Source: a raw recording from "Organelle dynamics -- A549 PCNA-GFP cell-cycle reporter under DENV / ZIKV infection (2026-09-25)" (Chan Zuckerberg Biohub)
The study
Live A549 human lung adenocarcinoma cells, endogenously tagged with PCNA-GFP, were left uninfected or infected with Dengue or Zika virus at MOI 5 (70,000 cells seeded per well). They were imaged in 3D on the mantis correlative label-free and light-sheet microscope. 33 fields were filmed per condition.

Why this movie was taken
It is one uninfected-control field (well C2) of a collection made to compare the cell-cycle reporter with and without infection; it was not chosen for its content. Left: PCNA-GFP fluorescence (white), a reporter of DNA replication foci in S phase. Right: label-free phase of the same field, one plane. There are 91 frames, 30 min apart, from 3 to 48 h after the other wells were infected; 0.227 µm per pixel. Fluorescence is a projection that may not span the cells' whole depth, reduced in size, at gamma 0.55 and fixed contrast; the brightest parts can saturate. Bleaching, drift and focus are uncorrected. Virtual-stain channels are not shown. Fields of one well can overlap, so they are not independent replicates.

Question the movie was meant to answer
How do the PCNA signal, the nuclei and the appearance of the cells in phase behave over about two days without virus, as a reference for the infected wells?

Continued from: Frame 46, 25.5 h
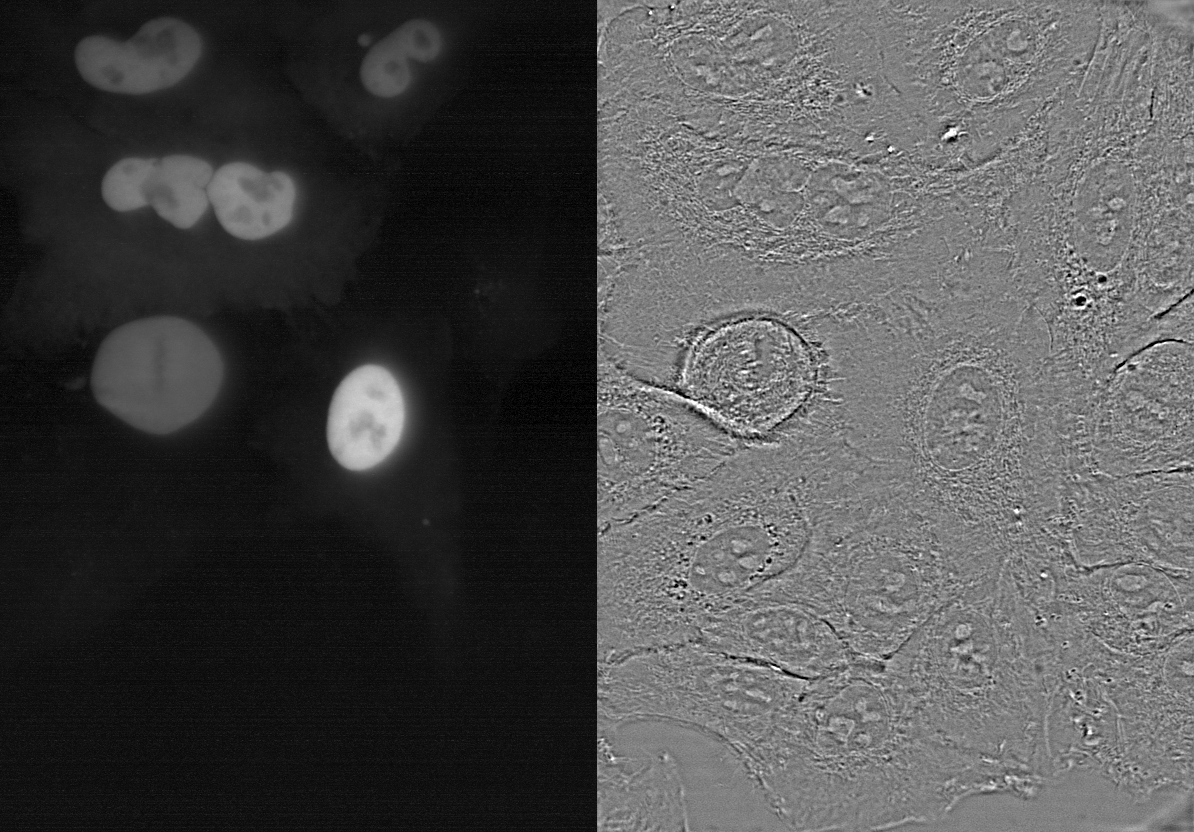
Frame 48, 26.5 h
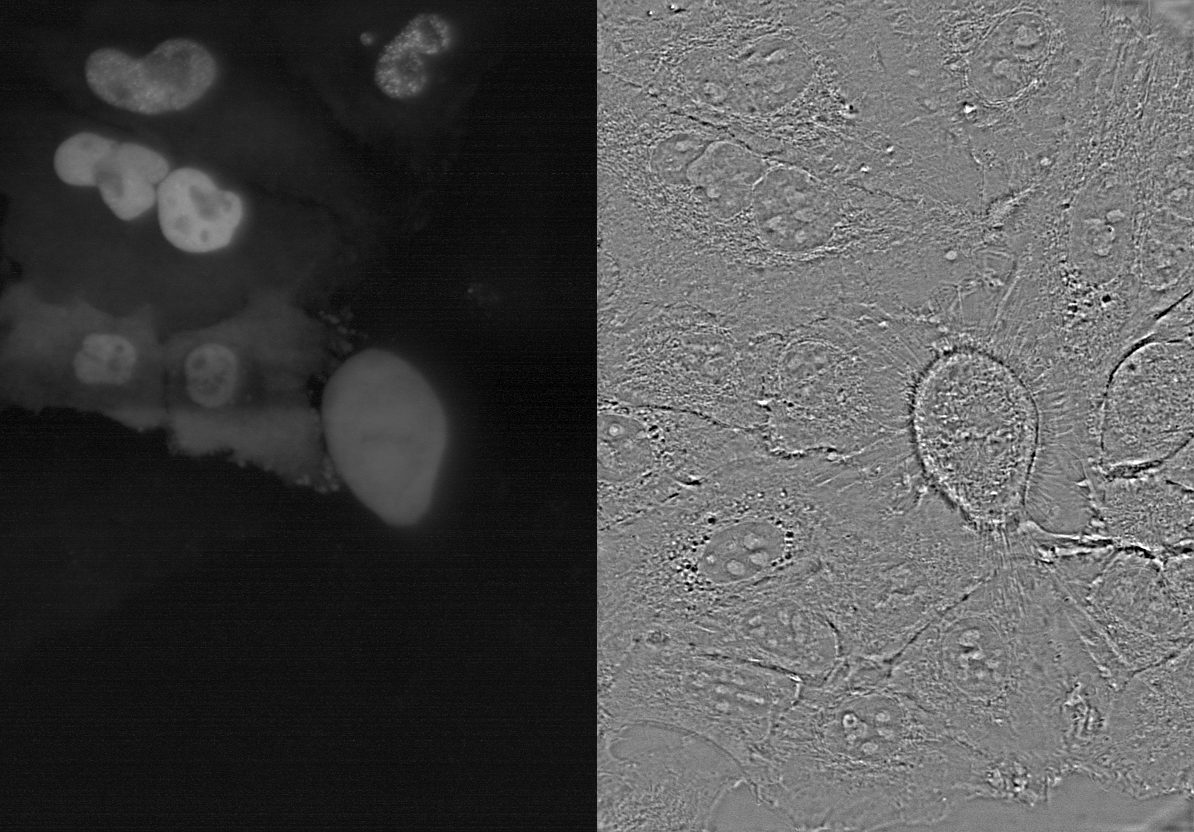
The left-central cell completes a bipolar division, confirming the metaphase reading. By 26 h two daughters lie on either side of the former plate, each with one nucleus already slightly richer in PCNA than its cytoplasm, so envelopes have re-formed and import has begun. By 26.5 h they have respread and dark nucleoli are returning, while much PCNA remains cytoplasmic.

The right-central cell follows about 1–1.5 h behind. Its nucleus is intact at 26 h; by 26.5 h PCNA fills a rounded cell crossed by a faint dark bar, probably its metaphase plate, lying across the long axis. Its G2 lasted about 2.5 h, longer than its partner's.

Two multipolar daughters, with the bean-shaped and the small bilobed nucleus, acquire PCNA foci between 26 and 26.5 h and so enter S phase after a G1 of only about 5–5.5 h. Abnormal division has not blocked replication. Both nuclei of the binucleate daughter stay smooth, probably still in G1, their shared cytoplasm perhaps keeping them in step.

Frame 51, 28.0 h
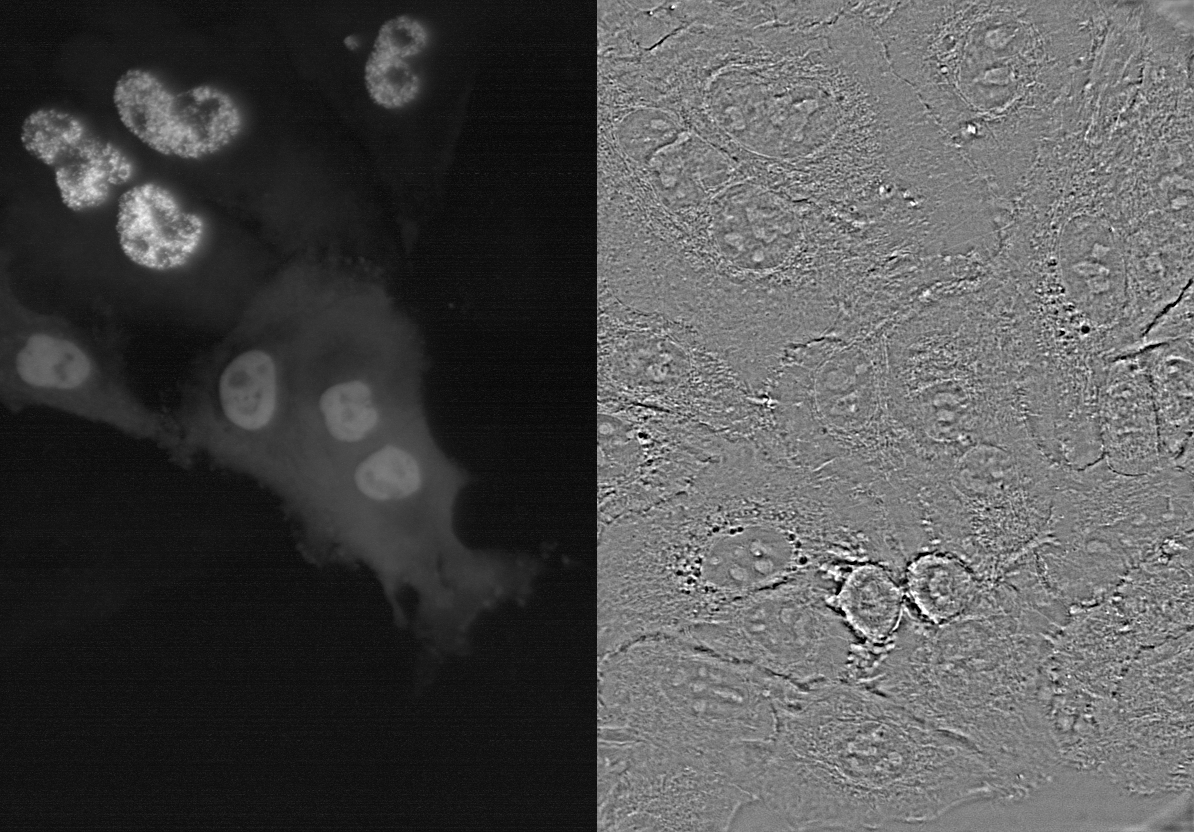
Both nuclei of the binucleate multipolar daughter enter S phase together: smooth at 26.5 h, they are densely punctate with PCNA foci by 27 h. This supports the earlier guess that shared cytoplasm, and so shared cyclin-CDK activity, times both nuclei alike. Their G1 lasted about 6 h, within an hour of the other two daughters, so all four nuclei now replicate despite the abnormal mitosis and failed cytokinesis.

The right-central cell completes its division. Two bodies lie on either side of the former plate at 27 h, still mostly filled with diffuse PCNA; by 27.5 h each has a distinct nucleus, and by 28 h they have respread. All four daughters of the central cells are now smooth, with dark nucleoli, as expected in early G1.

PCNA-poor neighbours also divide: one at the right edge rounds with a plate-like bar at 27 h and becomes two adjoining cells. Two more round below centre at 27.5 h; by 28 h one is a compact pair and the other has flattened again with a blebbing margin, probably after dividing too.

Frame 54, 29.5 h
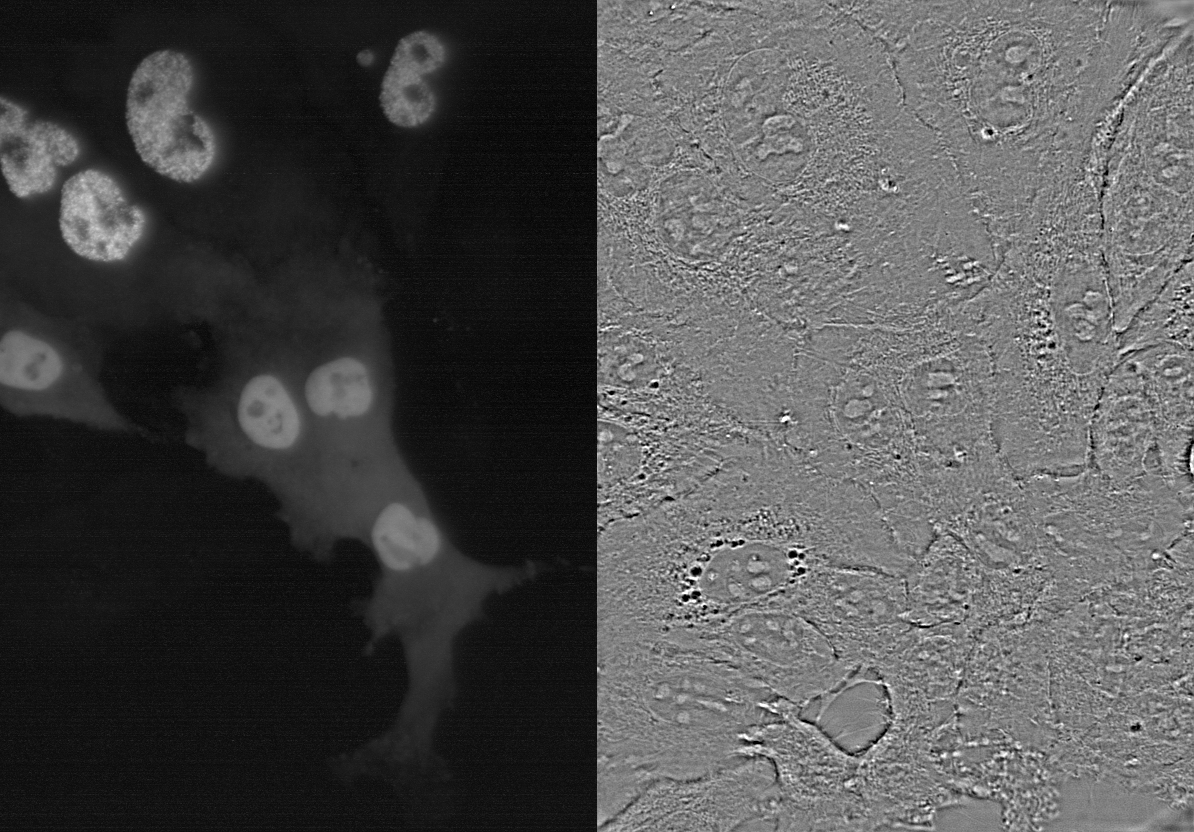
All four multipolar-derived nuclei continue through early S phase. Their PCNA foci become finer and more evenly spread, as in the central cells after entry, while the binucleate daughter's pair, which entered later, keeps the coarser, brighter pattern. This fits a shift from a first burst of loading to many dispersed replication sites.

The central cells' daughters remain in early G1: all four nuclei are smooth, and the middle ones gradually enlarge as import and chromatin decondensation probably continue. The lower daughter moves away from the others and sends a long process past the bottom cells, mostly by 29 h.

The PCNA-poor compact pair respreads by 28.5 h, while two cells below it retract, leaving radial fibres. The nearer one is two adjoining, blebbing bodies by 29 h, so it has probably divided; the lower one is fully round at 29 h. By 29.5 h the round body is gone and flattened cells surround a patch of bare substrate. Division is likely there too, but its daughter nuclei are not clear and detachment is not excluded.

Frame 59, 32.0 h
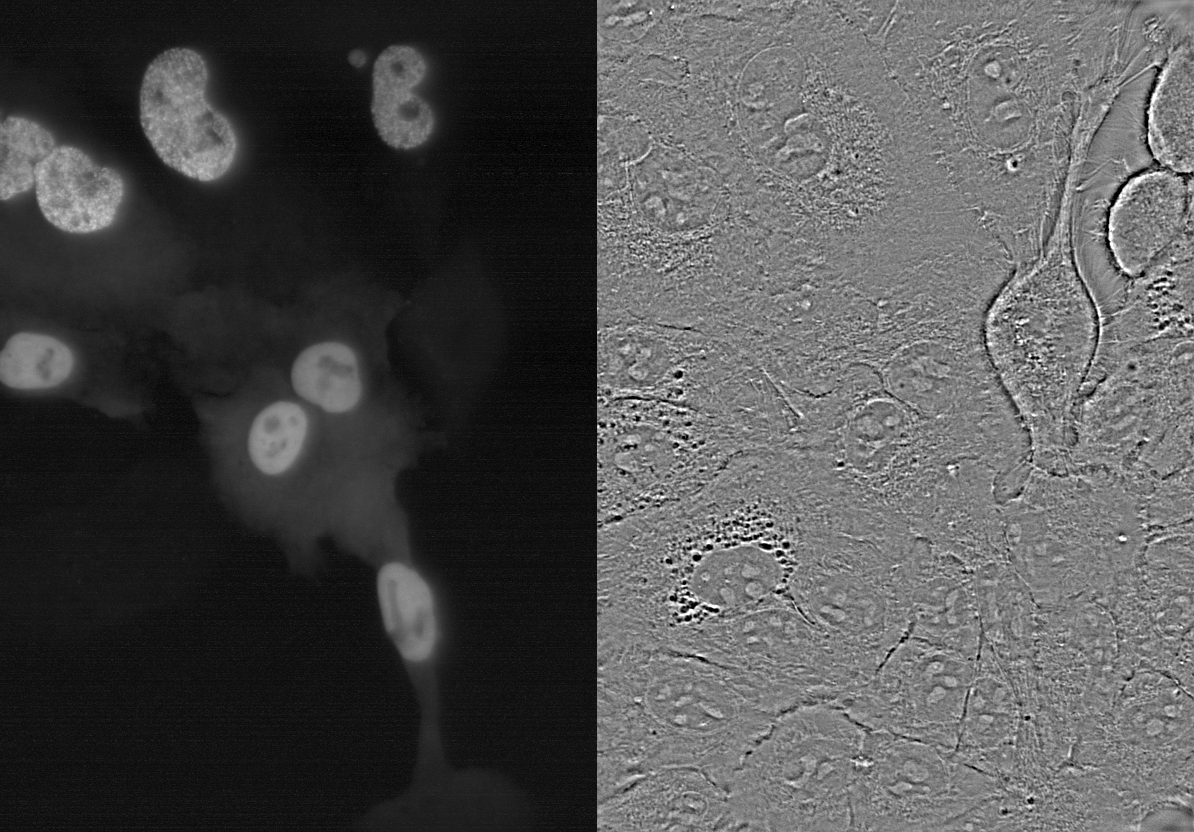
The four multipolar-derived nuclei keep replicating. The binucleate daughter's PCNA foci become finer, converging on its sisters' pattern, and its two nuclei end up side by side. The probable micronucleus stays beside the bilobed nucleus, so chromosomes mis-segregated at the multipolar mitosis have not rejoined it.

The central cells' four daughters remain in G1, smooth with dark nucleoli about 5–6 h after division. The lower one drops its side protrusion by 30 h and migrates away. Its nucleus elongates along the direction of travel as its process narrows behind a broadening leading edge, probably under cytoskeletal tension.

PCNA-poor cells keep cycling. The bare patch closes by 30 h and paired nuclei lie nearby by 30.5 h, favouring division over detachment. At the right edge, one cell retracts by 31.5 h and two rounded bodies are present at 32 h, perhaps daughters. Their neighbour then pulls into a spindle shape and loses its visible nucleus, probably entering mitosis. Faint even signal now fills its outline, but its nucleus was never brighter than its cytoplasm beforehand, so this is probably autofluorescence gathered in a thicker cell rather than tagged PCNA.

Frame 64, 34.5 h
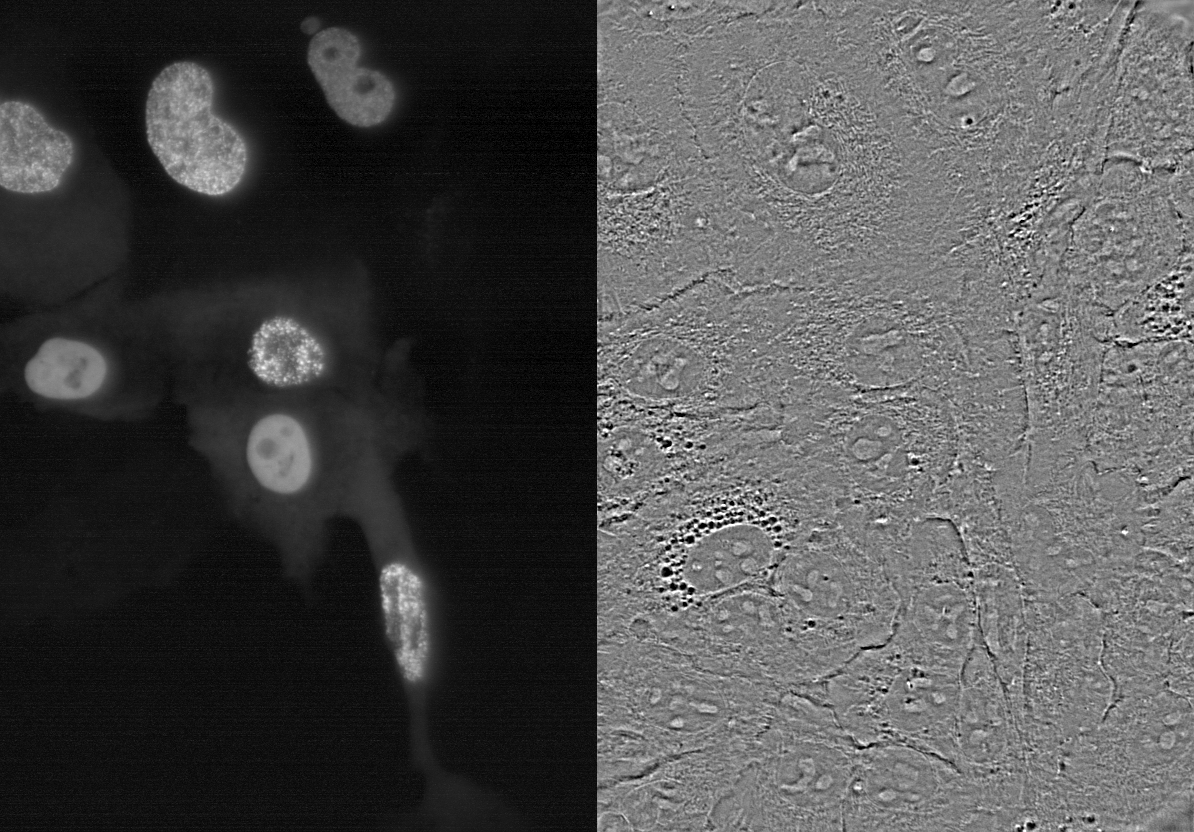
Two of the four central daughters, both born from the right-central cell, now cross from G1 into S phase. The elongated lower nucleus is smooth at 33.5 h and full of bright PCNA foci by 34 h. Its sister, the upper middle one, is only faintly speckled at 34 h, then breaks into dense foci around a dark interior by 34.5 h. G1 therefore lasted about 7–7.5 h, and the sisters entered within half an hour of each other although one had migrated away. The left and lower-middle daughters, born an hour earlier from the left-central cell, stay smooth, perhaps because CDK activity builds more slowly in that family. In other work, sister cells inherit similar p21 levels and their G1 lengths are correlated [PMC5364389].

The bean-shaped multipolar nucleus gains brighter foci, some along its rim, probably moving toward mid S. The bilobed nucleus instead becomes dimmer and smoother, with dark nucleoli. It may be leaving S early or have foci too fine to resolve. Its probable micronucleus persists.

At the right edge, the spindle-shaped cell is two bodies by 32.5 h that respread as elongated cells, supporting mitosis without full rounding in any frame. The neighbouring round pair flattens too.

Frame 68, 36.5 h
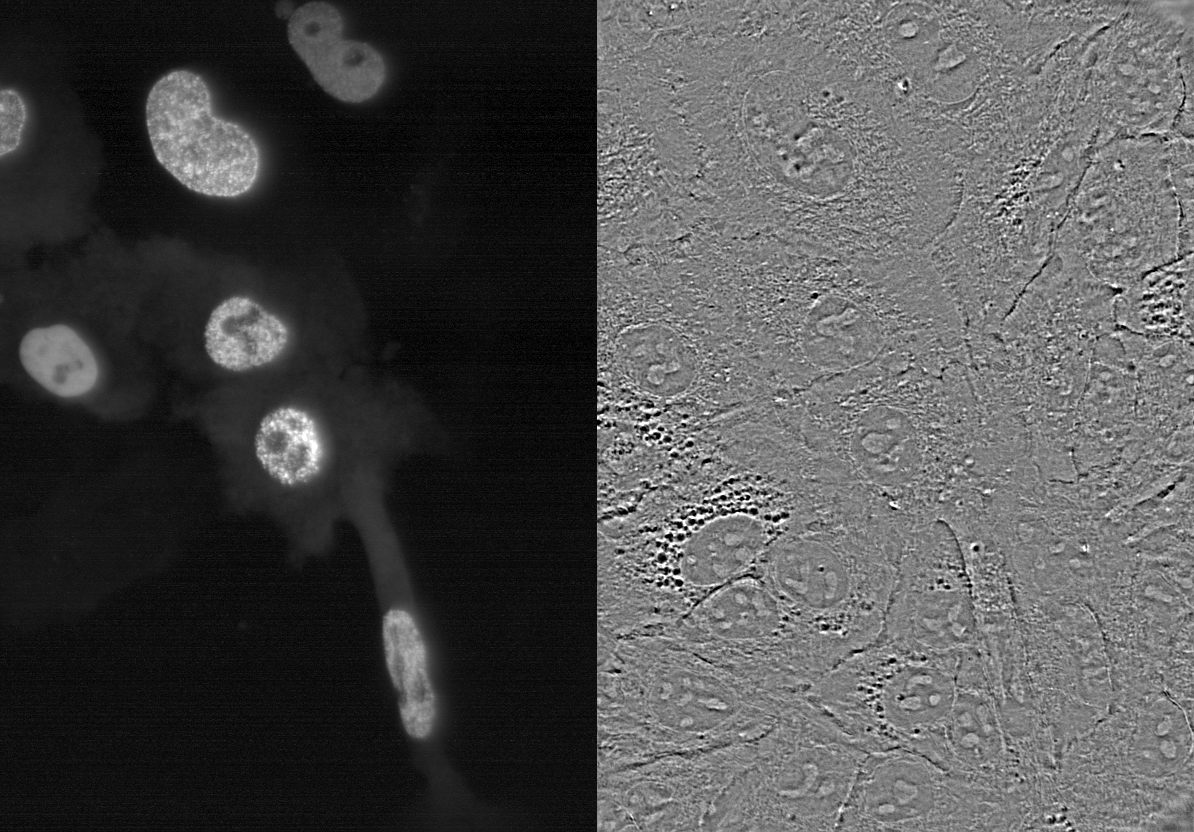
A third central daughter, the lower-middle one, crosses from G1 into S phase. Its PCNA is smooth at 35.5 h, unevenly speckled at 36 h and packed into bright foci by 36.5 h, so loading builds up within about an hour, as in its parents' generation. It was born from the left-central cell at 26 h, so its G1 lasted about 10 h, against 7–7.5 h for the first two. Its sister, the left daughter, remains smooth with dark nucleoli, so S-phase entry among these four related cells already spans more than 2.5 h.

In the two earlier entrants, foci become finer and more closely packed, repeating the progression into early S. The elongated cell's nucleus keeps moving away along its axis while replicating, so S phase does not halt migration.

The bean-shaped multipolar nucleus and the visible nucleus of the binucleate daughter now have a PCNA-lined rim with patchy interior foci, consistent with mid S. The bilobed nucleus stays dim and smooth, without returning foci, so leaving S early, or arresting, looks likelier than unresolved foci. Its probable micronucleus persists.

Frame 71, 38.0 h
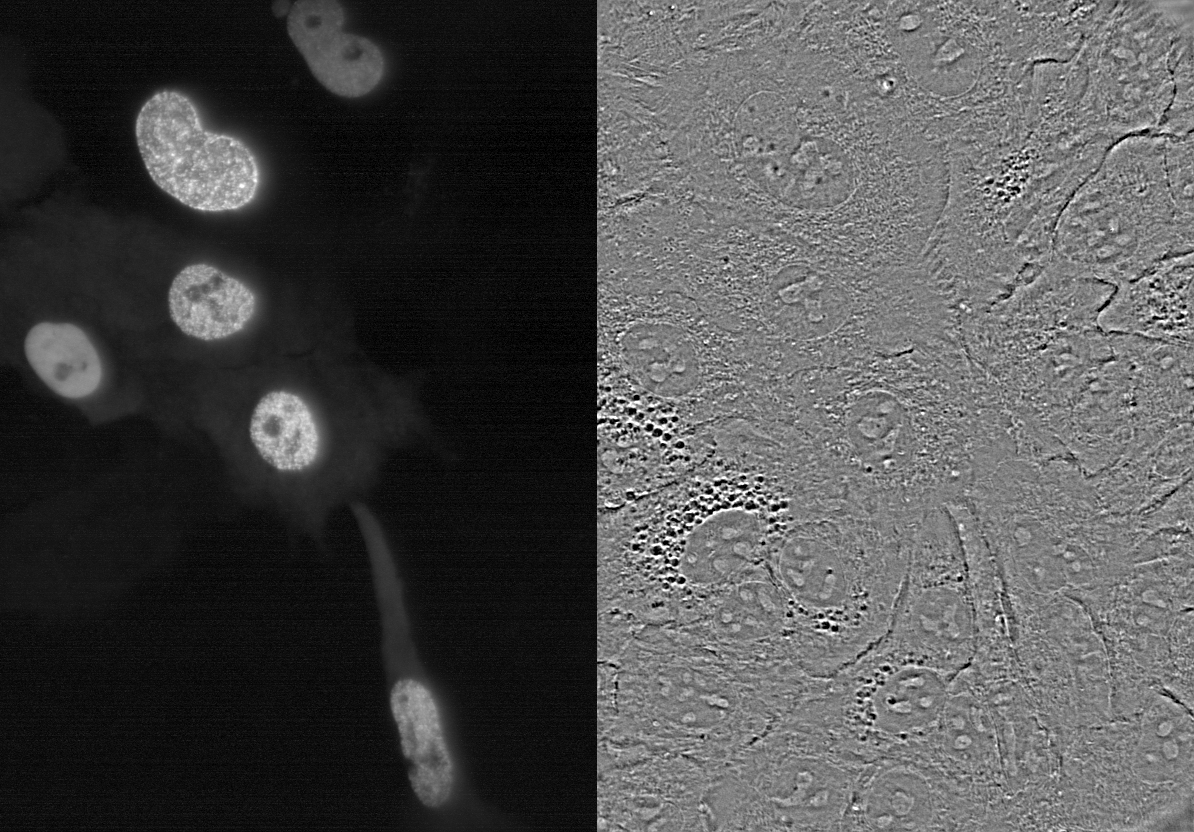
The newest S-phase nucleus, in the lower-middle central daughter, repeats its relatives' progression: its coarse, bright PCNA foci become finer and more even from 36.5 to 38 h, while dark nucleoli persist. The upper-middle daughter's foci are finer still, as expected of its earlier entry. The left daughter remains smooth 12 h after its birth, so it trails the first entrants by about 4 h. It may be accumulating CDK activity slowly or be pausing, and the movie cannot yet tell which.

The bean-shaped multipolar nucleus develops a sharper PCNA rim and brighter, more separate foci, consistent with replication at peripheral heterochromatin. About 12 h after entry it still looks mid-S, whereas the central parents were reaching late S by 11 h, so extra or damaged DNA may be slowing it. The bilobed nucleus stays smooth, with its probable micronucleus.

The elongated cell keeps migrating while replicating, its trailing process thinning as the nucleus advances.

Several PCNA-poor cells at the lower left now pack dense round droplets around their nuclei. These have grown from a sparse ring around one nucleus at about 25 h and are probably stored lipid.

